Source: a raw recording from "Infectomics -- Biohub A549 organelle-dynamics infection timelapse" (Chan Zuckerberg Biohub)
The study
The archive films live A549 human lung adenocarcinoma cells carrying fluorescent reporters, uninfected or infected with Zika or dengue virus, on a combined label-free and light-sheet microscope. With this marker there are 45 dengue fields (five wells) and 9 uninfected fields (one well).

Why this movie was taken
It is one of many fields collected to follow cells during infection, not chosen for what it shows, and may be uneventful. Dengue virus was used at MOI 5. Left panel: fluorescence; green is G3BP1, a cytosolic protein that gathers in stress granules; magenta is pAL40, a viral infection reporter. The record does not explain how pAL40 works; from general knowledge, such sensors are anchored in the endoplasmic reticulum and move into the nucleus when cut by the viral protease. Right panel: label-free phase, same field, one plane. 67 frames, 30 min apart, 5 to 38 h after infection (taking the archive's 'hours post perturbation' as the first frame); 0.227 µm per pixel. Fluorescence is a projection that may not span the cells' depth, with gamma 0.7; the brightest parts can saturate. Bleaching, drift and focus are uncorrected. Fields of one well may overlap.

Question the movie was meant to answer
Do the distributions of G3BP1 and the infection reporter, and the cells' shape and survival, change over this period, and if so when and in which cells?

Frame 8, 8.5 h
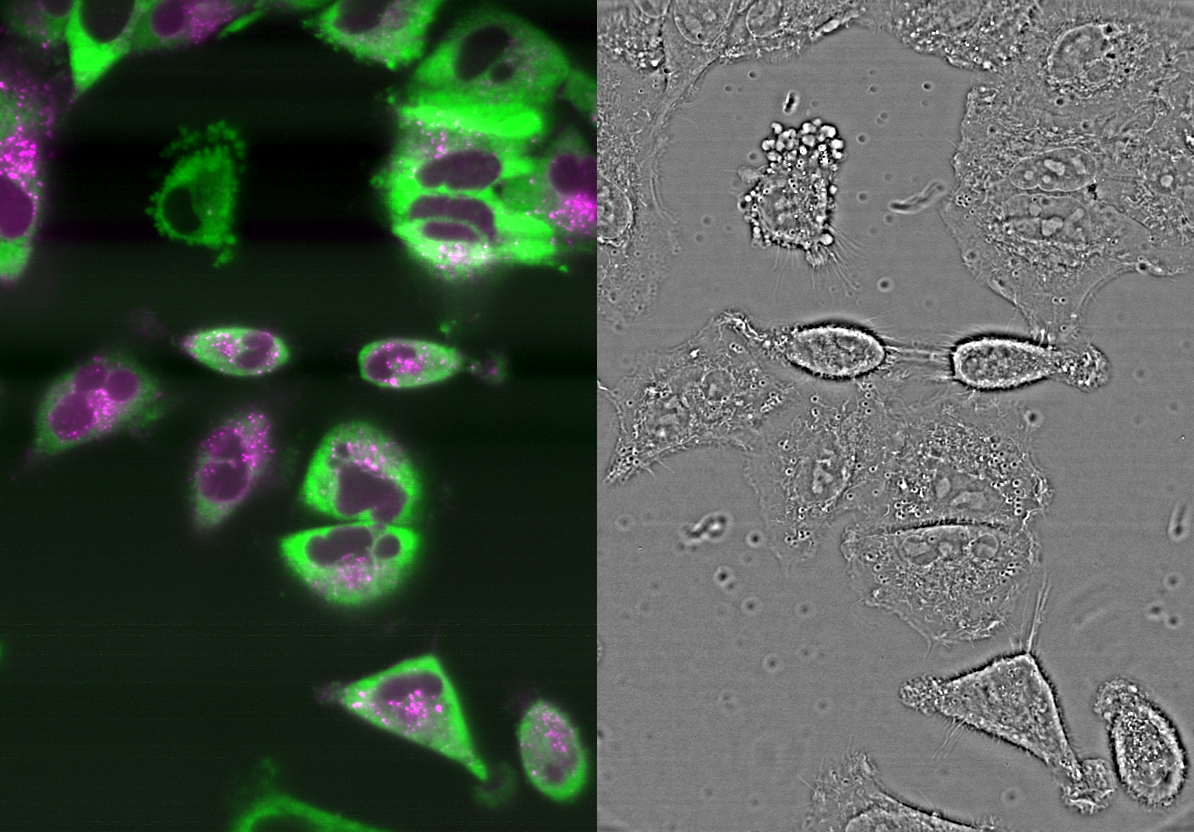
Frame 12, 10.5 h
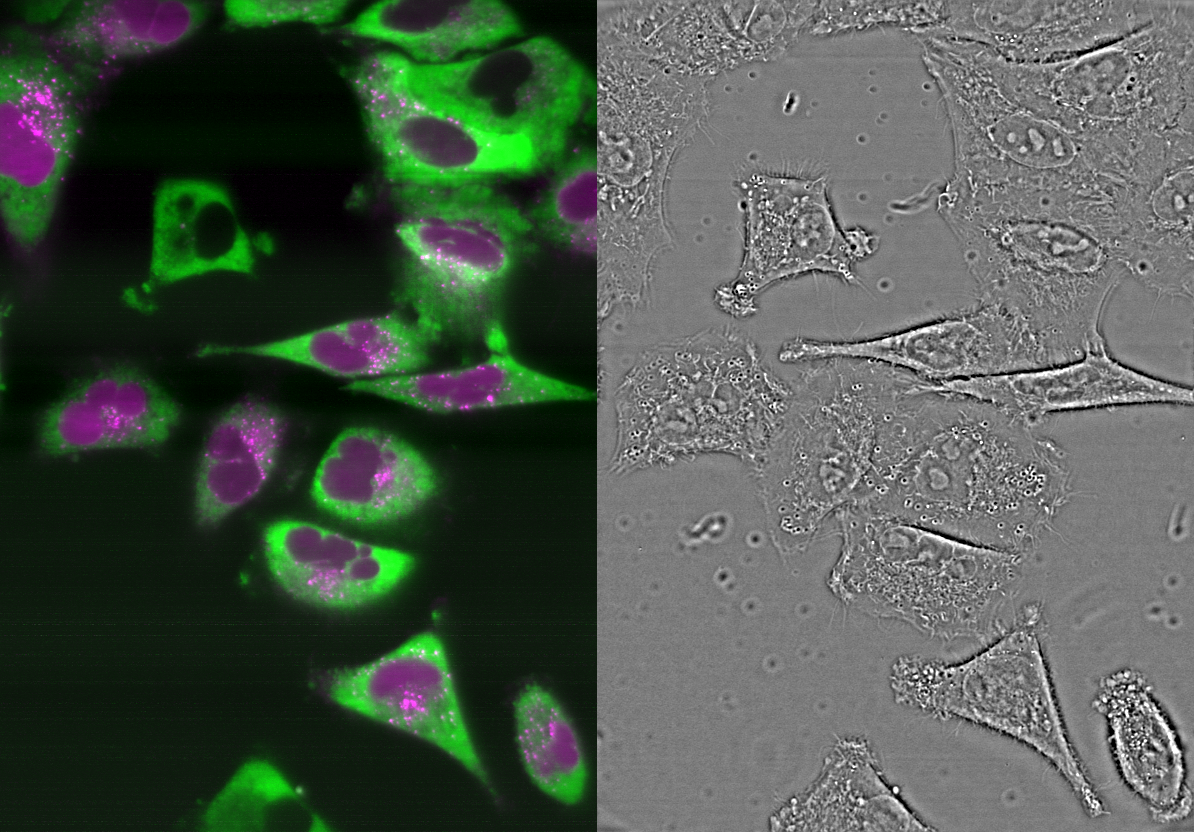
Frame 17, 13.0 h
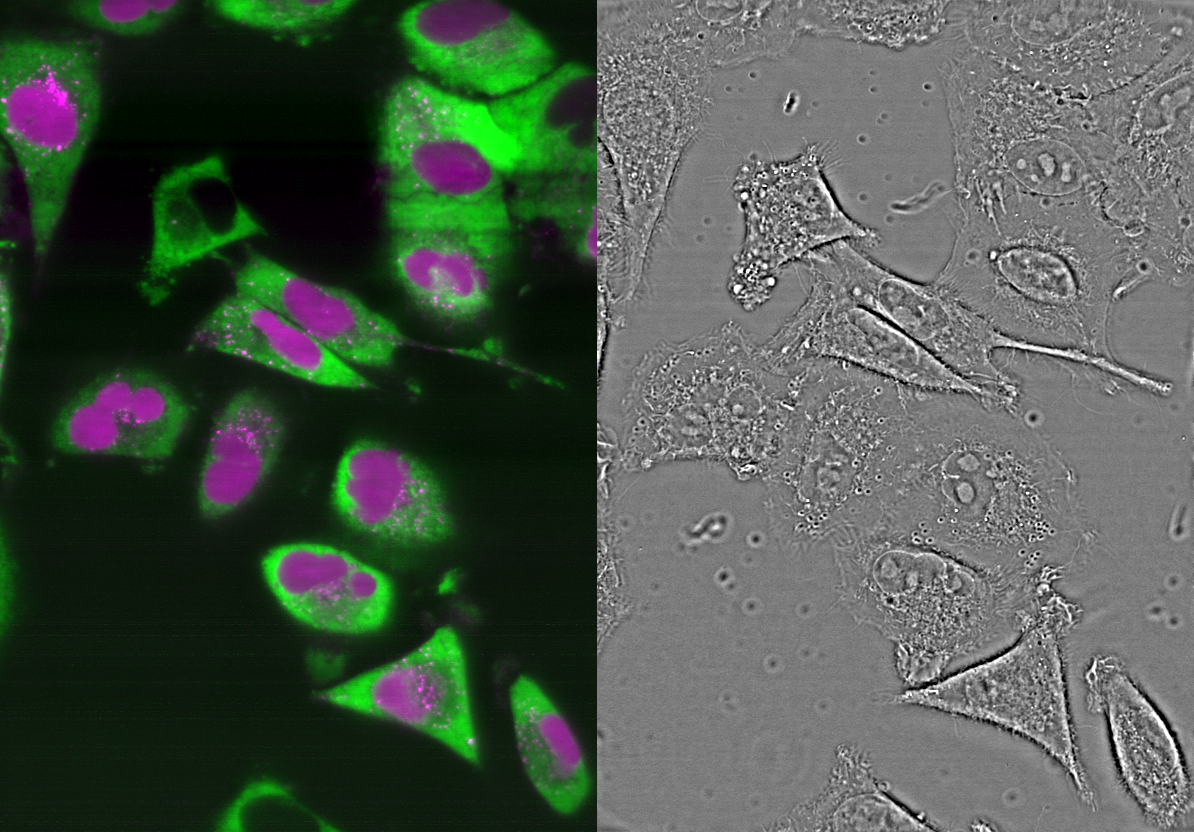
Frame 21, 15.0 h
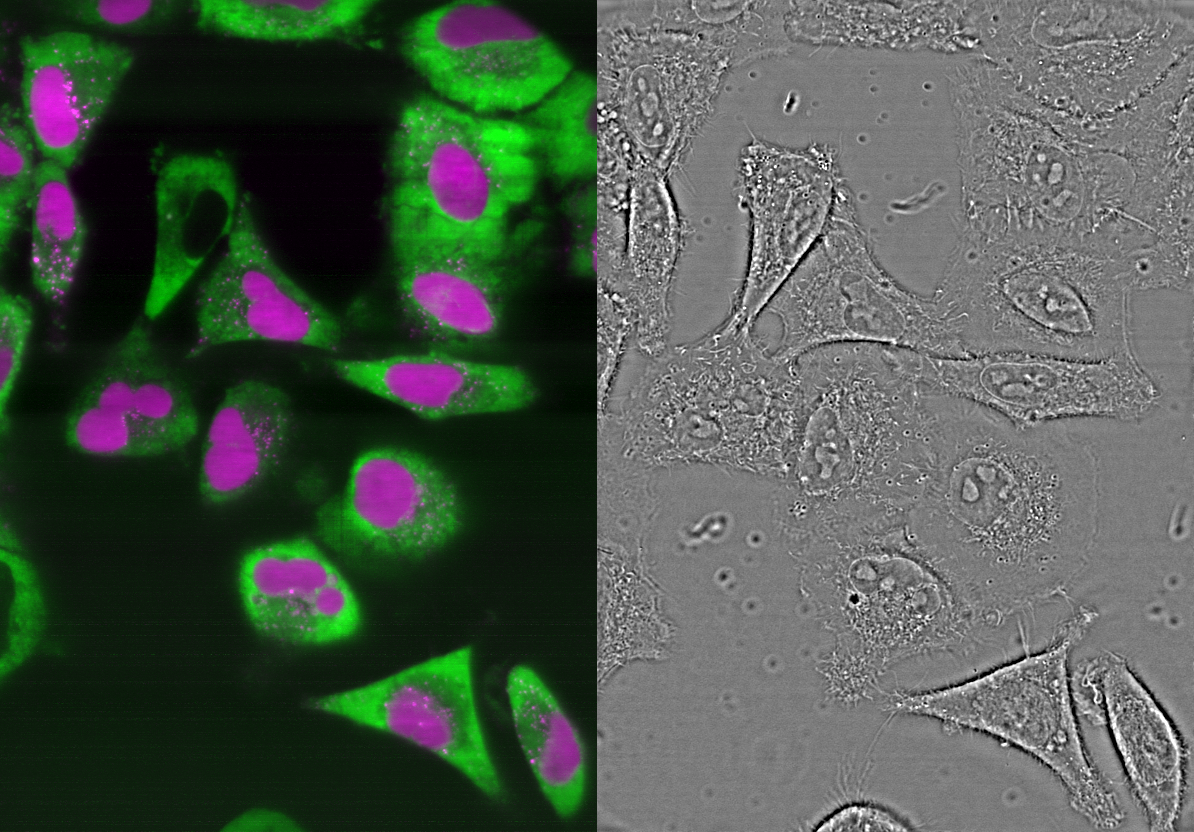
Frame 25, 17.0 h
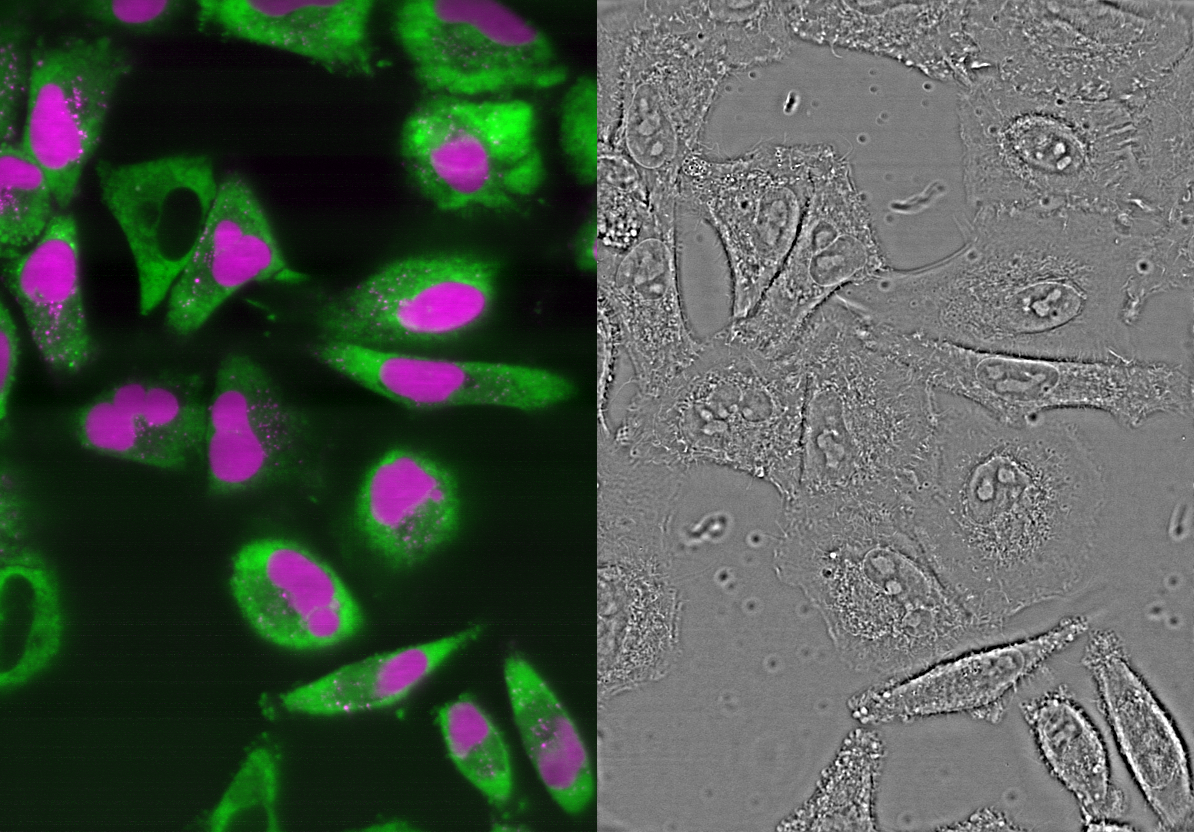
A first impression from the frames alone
Sister cells born of one probably infected mother take opposite fates. Seen by following positions through the sheets: one 8.0 h daughter (lobed nucleus) is the first granule-former and dies at 30.5 h, while its sister becomes the long-tailed central cell that vacuolates, builds the juxtanuclear G3BP1 body and is alive at 38.0 h. The lower 14.0 h daughter dies at 21.0 h, while its sister, the narrow upper-left cell, vacuolates, clears and survives. One 27.0 h daughter becomes pyknotic at 37 h while the other is still attached with vacuoles. Inferred: a shared mother, reporter level and probable virus load do not fix whether a cell takes the granule, vacuole or death route; chance differences or unequal inheritance of replication sites after birth may decide. The notes treated these cells separately and did not link them as sisters.

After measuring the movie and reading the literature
Sisters of infected cells often die apart
In dengue-infected A549 cultures, 7 of 13 followed sister pairs had one dead and one living daughter at the end of the film, which is no more than chance would give, and in about half of the pairs both daughters had passed through the same visible changes, so "opposite fates" is not shown.

What could not be tested comes first: whether infected sisters are more or less alike than matched unrelated cells. That needs hundreds of blind-scored pairs with censored survival statistics. Here there are 13 pairs, scored by eye, unblinded.

The first reader saw three dividing cells whose daughters ended differently and proposed that the mother does not fix the route to granules, vacuoles or death. The lineages are real. At full frame rate, daughters born at 8.0, 14.0 and 27.0 h can be followed to a death at 30.5, 21.0 and 37.0 h in one sister, with the other attached at 38 h. Two further pairs in the field are also dead/alive.

"Opposite fates" is too strong for two of the three. Granules, vacuoles and death are not alternative routes. In the 8 h pair both sisters vacuolated and both gathered G3BP1 beside the nucleus; in the 27 h pair both vacuolated and then one died. Over 13 pairs in four dengue fields, a shared step was seen in 6, divergence in 4, and 3 could not be judged. The 14 h pair is a genuine case of divergence, as are two pairs in well B1 and one in A2, where nuclear reporter reached about 56 in one sister and 19 in the other.

Death was discordant in 7 of 13 pairs, with no pair both dead. Chance gives that with probability 0.33 pooled. In the main field all 5 pairs are discordant, chance probability 0.13, or 0.23 without a pair at the frame edge; had the film ended 1.5 h earlier it would be 0.67. Three of the seven deaths fall in the last hour. The counts fit independent death times and equally a modest similarity cut off by the end of filming.

Reporter level did not order death in the five dying/surviving pairs measured. Whether sisters share reporter level is unsettled: a pooled shuffle said yes (p=0.004), but within field and frame p is 0.07, 0.33, 0.33 and 0.60.

Deaths and vacuoles appear in phase as well as fluorescence, so the projection did not make them; it could affect apparent G3BP1 patches and reporter values. The uninfected field, sampled sparsely, showed no nuclear reporter or obvious death. Virus load and inheritance of replication sites are not visible, so the proposed cause is untested.

There is no source paper. The nearest work opened, on cisplatin-treated sisters, found about 80% shared fate (PMC6299096). What remains new is a small set of dengue cases, too few to differ from it.

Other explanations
1. True divergence after birth, for example unequal inheritance of virus or replication sites (about 20%). For: 4 of 13 divergent pairs, including the A2 f29 reporter divergence and strong granules in only one B1 f13 sister within about 1-1.5 h of division (f15-17). Against: in 6 of 13 pairs the sisters share a step; no virus marker, so untested. 
2. Sisters more alike than chance in timing, hidden by censoring (about 10%). For: vacuole onset pairing and some reporter comparisons (p 0.02-0.07). Against: f49 comparison p=0.60; no pair with both dead; onsets by eye. 
3. Identity swap (about 3%). Against: full-rate views and persistent nuclear shapes. I made such an error myself at every second frame in B1. 
4. Death unrelated to virus (light, reporter or division stress; about 2% as sole cause): not excluded for single cells; only one uninfected field, sparsely sampled. 
5. Display artefact: unlikely for deaths and vacuoles, which are seen in single-plane phase as well as fluorescence. The projection, gamma and bleaching could alter apparent granules, juxtanuclear patches and pAL40 values (overlap, rounding, focus), so these are descriptive.

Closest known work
Nearest, opened (passages): PMC6299096, lineage tracking of colon cancer cells under cisplatin; sisters shared death/survival about 80% of the time against about 53% if independent; apoptosis times correlate (rho about 0.64). Same question; differs in drug not virus, hundreds of pairs, and clear concordance. 
PMC9640912, opened (passages): dengue protease reporter moving to the nucleus in U2OS cells, per-cell kinetics; no sister analysis in the passages read. 
PMC5785974 (abstract only): mitochondrial content sets death fate and timing in clonal HeLa under TRAIL. 
PMC6303304 (abstract only): sister correlations of division and apoptosis timing under drug. 
What is left as new: only a small set of dengue-infected sister pairs, too few to say whether they differ from the cisplatin result. Searches for sister fate in RNA virus infection gave no direct match, in a limited index.

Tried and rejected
Identity swap in pair 1: rejected. Debris at f33 belonging to the lobed neighbour: rejected. A seeming B1 sister pair with opposite fates at f29-33: rejected, the cells come from different mothers (f6 and f13). My own first claim that sisters' reporter levels are alike (p=0.004): withdrawn as a general claim, because it weakens within field and frame (p 0.067, 0.33, 0.33, 0.60). The pooled death count was re-run by field. Automatic nuclear tracks jumped or were lost for some cells (A2 f14 lower daughter, B2 second daughter and main f32 lower daughter lost at f40; dead cells), and the series labelled B1P1 (false pair) was discarded. Ring granularity and phase texture were too noisy for onset times and were not used. Repeated frames: none; saturation low after f20.

